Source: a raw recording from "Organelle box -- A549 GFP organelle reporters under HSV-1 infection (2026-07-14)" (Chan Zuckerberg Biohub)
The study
Live human A549 lung adenocarcinoma cells, each well carrying one GFP-tagged organelle marker, are left uninfected or given mCherry-tagged herpes simplex virus 1 (HSV-1) at MOI 3, and imaged on a spinning-disk confocal every 3 h. This marker was filmed in 32 infected fields (wells C1, D1) and 16 uninfected fields (wells A1, B1).

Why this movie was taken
It is one field of a systematic collection covering several organelle markers, not chosen for what it shows. Virus was added at 0 h. Four panels show the same field: top left, GFP-NCLN (endoplasmic reticulum marker), maximum projection that may not span the full cell depth; top right, label-free phase, one plane; bottom left, viral mCherry, which reports infected cells, one plane; bottom right, Hoechst (DNA), one plane. There are 7 frames, at 0, 3, 6, 9, 12, 15 and 18 h; 0.351 µm per pixel. Fluorescence is reduced in size, shown at gamma 0.7 with fixed contrast, and may saturate; bleaching, drift and focus are uncorrected. Cells can move, divide or detach unseen between frames, and fields of one well may overlap.

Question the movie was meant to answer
Do the ER marker, cell shape, nuclear DNA stain and viral mCherry signal change over 18 h after virus addition, and if so when and in which cells?

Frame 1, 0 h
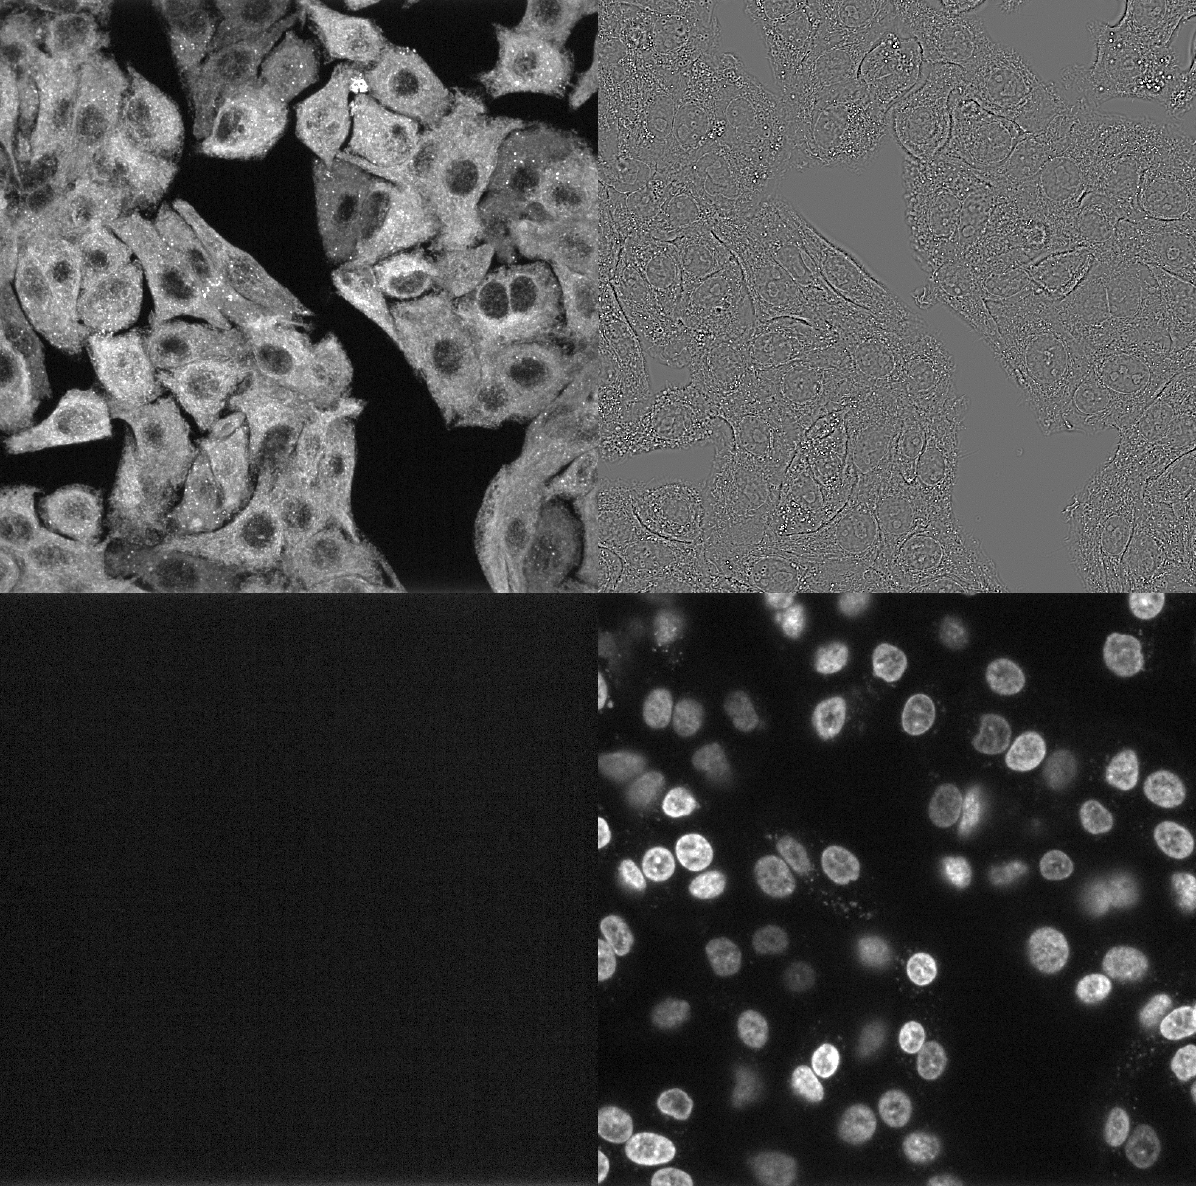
These A549 cells are lung epithelial cells growing as flat, adherent islands, and they are still in their pre-infection state. GFP-NCLN labels nicalin, an ER membrane protein known from other work to sit in a complex beside the Sec61 translocon, where it helps multi-spanning membrane proteins insert. The marker therefore follows the membrane system that makes much of the cell's membrane and secretory protein, and that is continuous with the outer nuclear membrane. HSV-1 is known to exploit both: it replicates its DNA in the nucleus, makes its glycoproteins at the ER and sends capsids out through the nuclear envelope. The experiment asks whether ER, chromatin and cell shape change as viral mCherry appears.

At 0 h no cell shows mCherry above background, as expected before viral genes can be expressed. The ER fills the cytoplasm as a fine meshwork out to the cell margins and leaves the nuclei dark. Marker level differs between neighbours, so each cell is best compared with itself. Scattered bright puncta, possibly marker aggregates or lysosomal material, are present already and cannot be attributed to infection. Nuclei are mostly smooth ovals with textured chromatin, the blurred ones probably lying outside the single plane. Cells remain spread and in contact around open gaps, and one appears binucleate.

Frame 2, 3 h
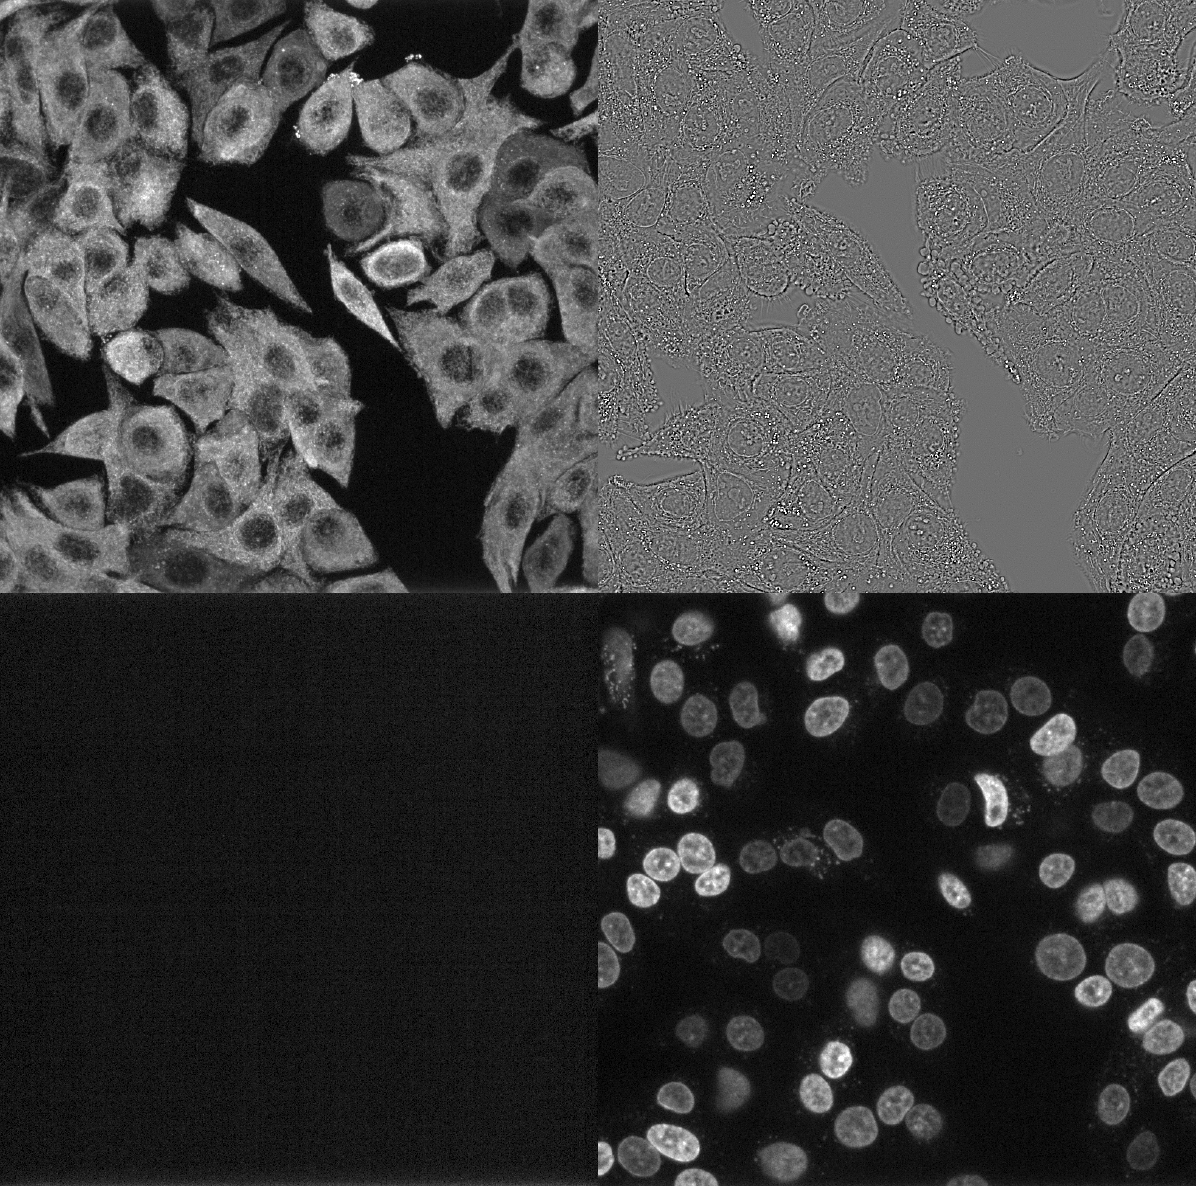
By 3 h the A549 islands are loosening. Cells have drawn in their margins and lost contact with neighbours, so new gaps run through the once continuous sheet, and covered area slips from about 73% to 69%. Some bordering cells are now narrow spindles, and a few are compact and rounded, with brighter nicalin signal, probably because the same ER is packed into a thicker cell. This suggests altered adhesion and actomyosin tension. Uninfected fields spread slightly over the same 3 h while other infected fields shrink, so ordinary migration is a poor explanation. The trigger is open: in corneal cells the immediate-early protein ICP4 activates a cytoskeletal regulator (PMC10385634), but in fibroblasts rounding fails when late viral translation shuts off (PMC10317221).

No cell shows mCherry above background. That does not exclude entry or early viral transcription, since the tagged product may be scarce or made later.

The ER remains finely distributed around dark nuclei, so contraction precedes any obvious ER breakdown. Many bright nicalin puncta have faded, as the brightest do in an uninfected field, so this need not reflect infection. Most nuclei remain oval with textured chromatin; one is bright and curved, probably deformed by crowding or retraction.

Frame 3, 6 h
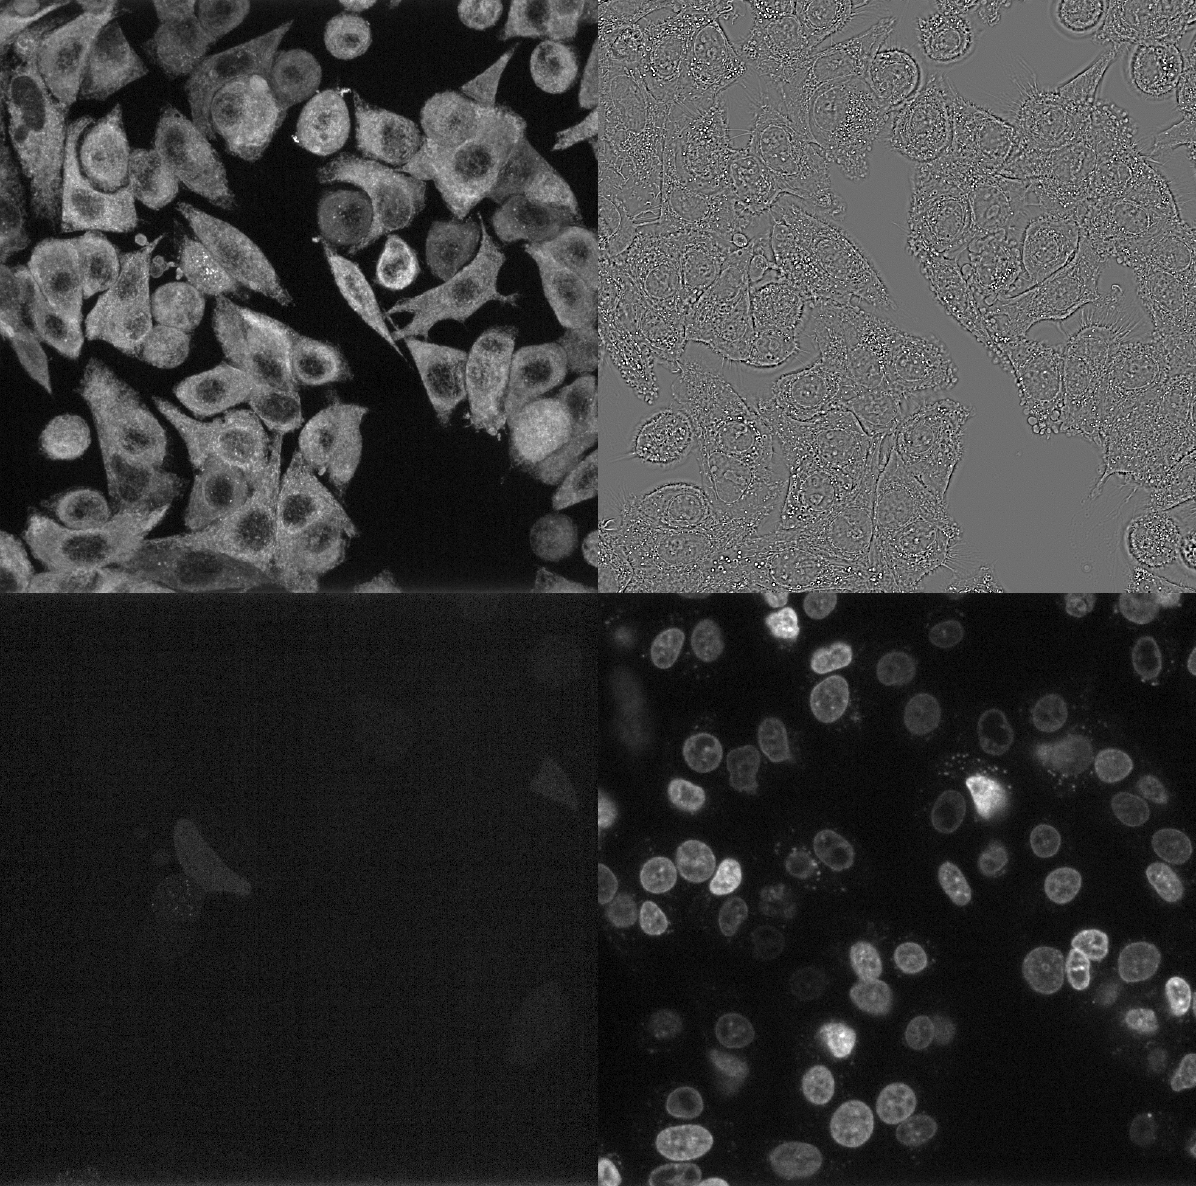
The first infected cells have now built up enough tagged viral product to see: faint mCherry appears in about eight cells between 3 and 6 h. The clearest fills a cell lying against a spindle-shaped neighbour, and an adjacent rounded cell shows weaker, speckled signal. Because detection lags entry, mCherry-negative cells may also be infected.

Many more cells have retracted or become spheres, most without detectable mCherry, and cover falls to about 59%, while uninfected fields keep spreading. Their nuclei show no clear mitotic condensation, so loss of adhesion and cortical contraction, probably virus-driven, explain the rounding better than division. It could precede visible reporter, although one plane may miss weak signal in tall cells.

The ER stays a fine network in spread cells. The clearest mCherry-positive cell has gained bright nicalin puncta since 3 h, with ER-marked blebs or fragments nearby; virus-related aggregation is possible there, though this is one cell. A few nuclei now have dim interiors and brighter rims. Two of them lie in faintly mCherry-positive cells, which favours early chromatin displacement by viral replication compartments, although across the whole field rims are no commoner than at 3 h.

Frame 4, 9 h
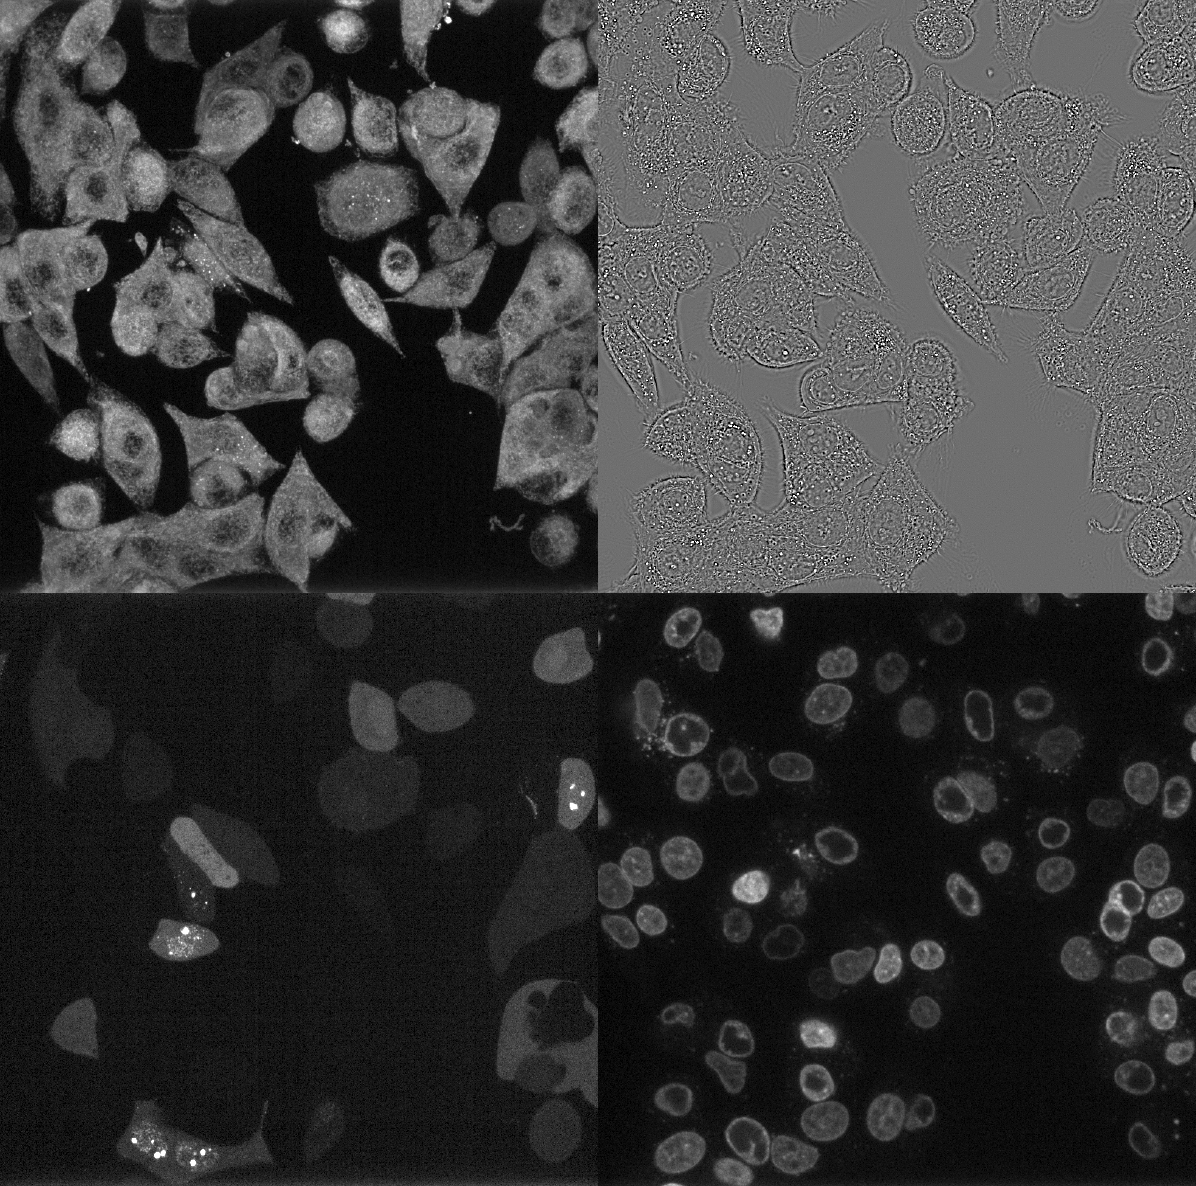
Between 6 and 9 h infection moves from first detection into widespread viral expression: mCherry rises from about eight faint cells to more than twenty, at very different levels. That spread probably reflects uneven virus dose and timing of entry. Most cells hold the product diffusely, but a few have bright foci that overlap their nuclei, including both nuclei of one spread cell. Such foci could mark viral replication or capsid assembly sites, but some tagged capsid proteins also aggregate in nuclei (PMC3432071), and the tagged product here is not stated.

More nuclei now show peripheral chromatin around dim interiors, including some with foci: over half of mCherry-positive nuclei against about a quarter of negative ones. Uninfected nuclei seldom look like this, which strengthens the 6 h suggestion that replication compartments are displacing host chromatin, although focus still contributes.

The cell with the clearest mCherry at 6 h has brightened and keeps its nicalin puncta. Puncta also appear in an apparently mCherry-negative cell, so they do not track reporter level. ER otherwise remains fine. Two neighbours now look like one weakly mCherry-positive body over two adjoining nuclei, perhaps by fusion, or by overlap. Rounding and mCherry remain poorly matched: some strongly positive cells stay spread.

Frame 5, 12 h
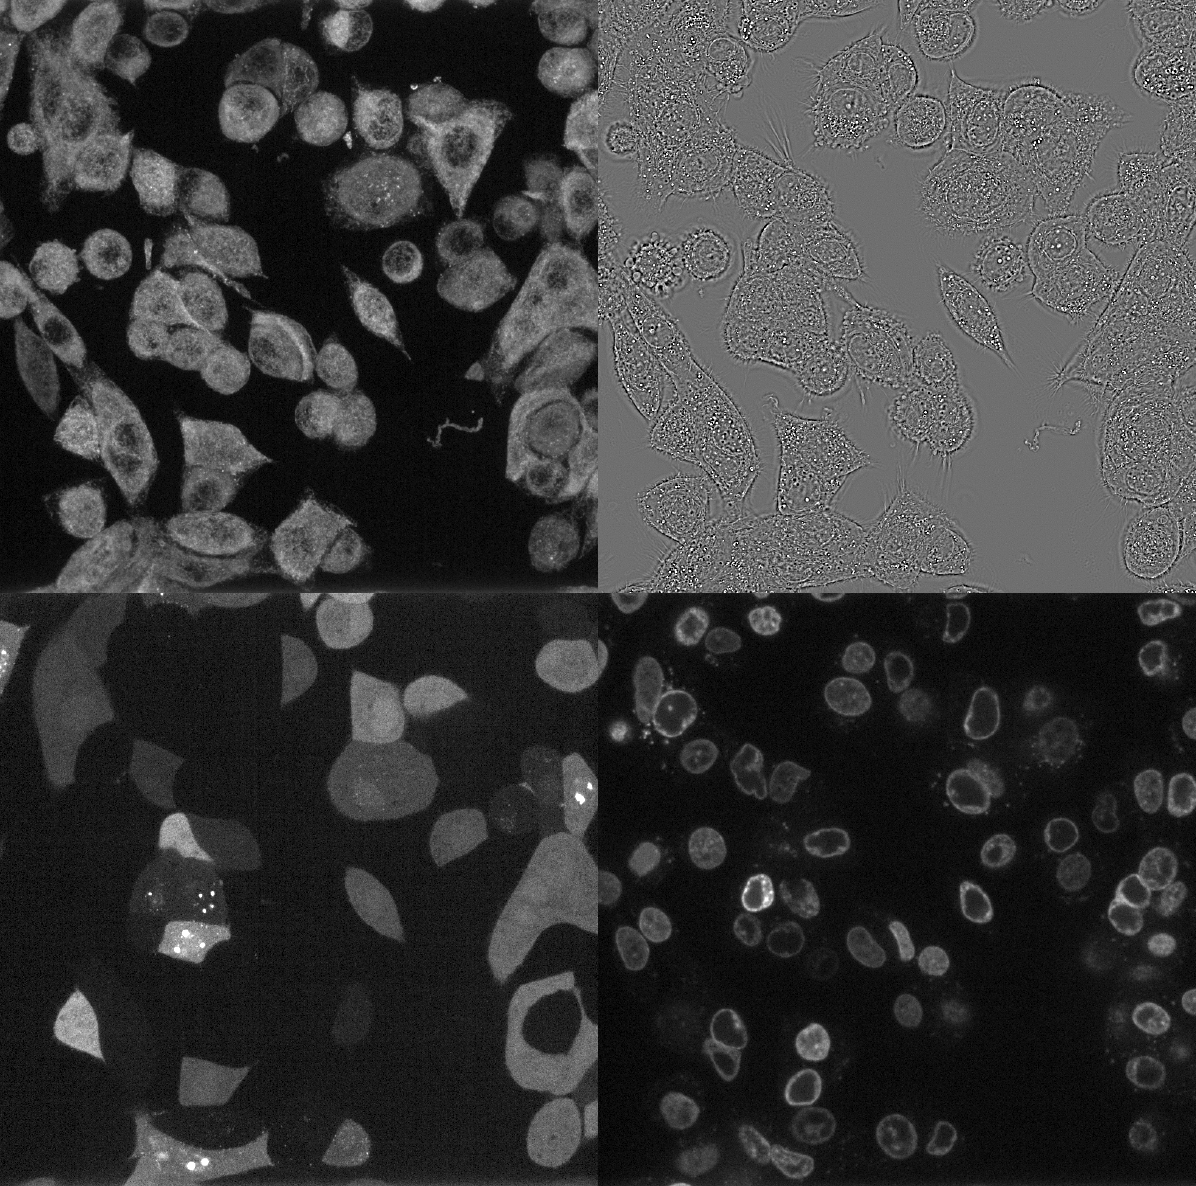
Infected cells are now loading up with viral product while host chromatin is pushed further aside. Diffuse mCherry has brightened in most cells already positive at 9 h, and the isolated spindle cell has become clearly positive without rounding. Foci are fewer and larger in the weakly positive cell that already carried them at 9 h, and small new foci appear over the nucleus of its rounded neighbour. The spread binucleate cell has fewer foci and more diffuse signal, perhaps because replication compartments merged, or because focus shifted. Rim-bound chromatin around dim interiors is sharper and now marks about two-thirds of mCherry-positive nuclei, supporting compartment growth.

The ER stays finely textured as cells contract further, to about 48% cover. Nicalin puncta persist in one large positive cell but have largely gone from the brightest early one, now shortened, so they look transient rather than progressive.

Two mCherry-negative cells look distressed: one is blebbing over a compact nucleus, and another is small with condensed DNA, suggesting death with little reporter made. A negative round cell also sits within the outline of a positive neighbour, by overlap or possibly engulfment.

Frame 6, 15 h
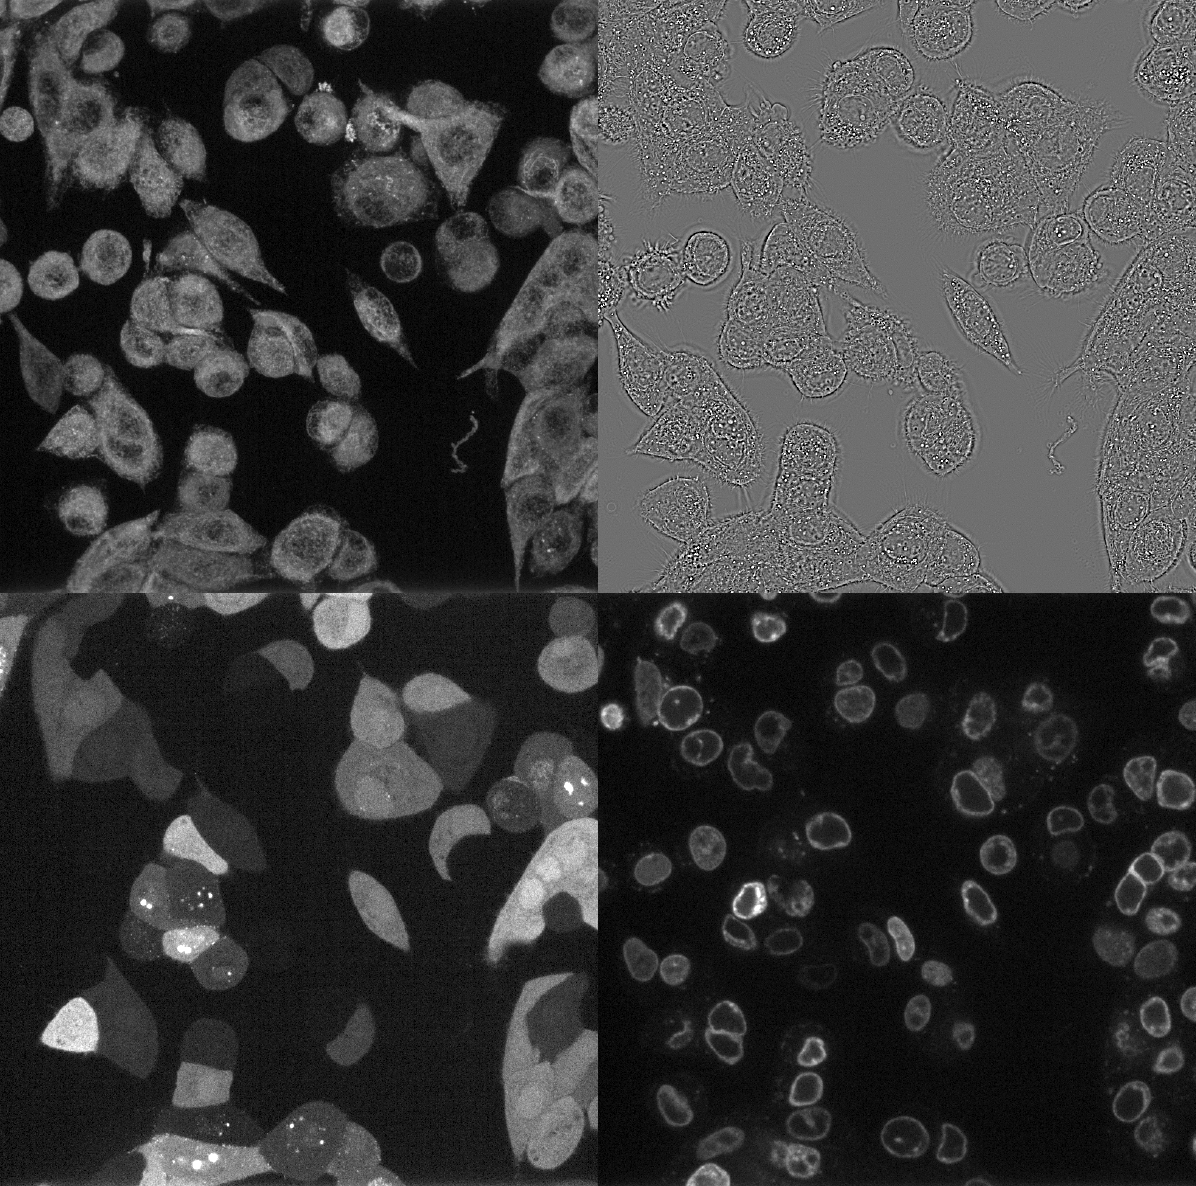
Viral expression is now reaching the cells that lagged, while cells that expressed early keep accumulating product. Several neighbours with no clear mCherry at 12 h are now faintly positive, probably a mix of slower first infections and virus passed on from earlier ones. A polygonal cell rounded up as its reporter appeared, yet a triangular cell turned positive while still spread, so the two remain only loosely linked.

In the large positive body, several nuclei now hold more mCherry than the cytoplasm, consistent with nuclear accumulation of tagged product. Larger foci have formed in one clustered nucleus, and more nuclei show rim-bound chromatin, as expected of growing replication compartments.

The two rounded neighbours with nuclear foci are drawing apart in reporter level: the one whose foci appeared later now has the brighter diffuse signal, so early foci do not predict faster accumulation. The enclosed round cell now lies at an open notch and is faintly positive, favouring overlap over engulfment.

The ER stays finely textured, even in strongly positive cells.

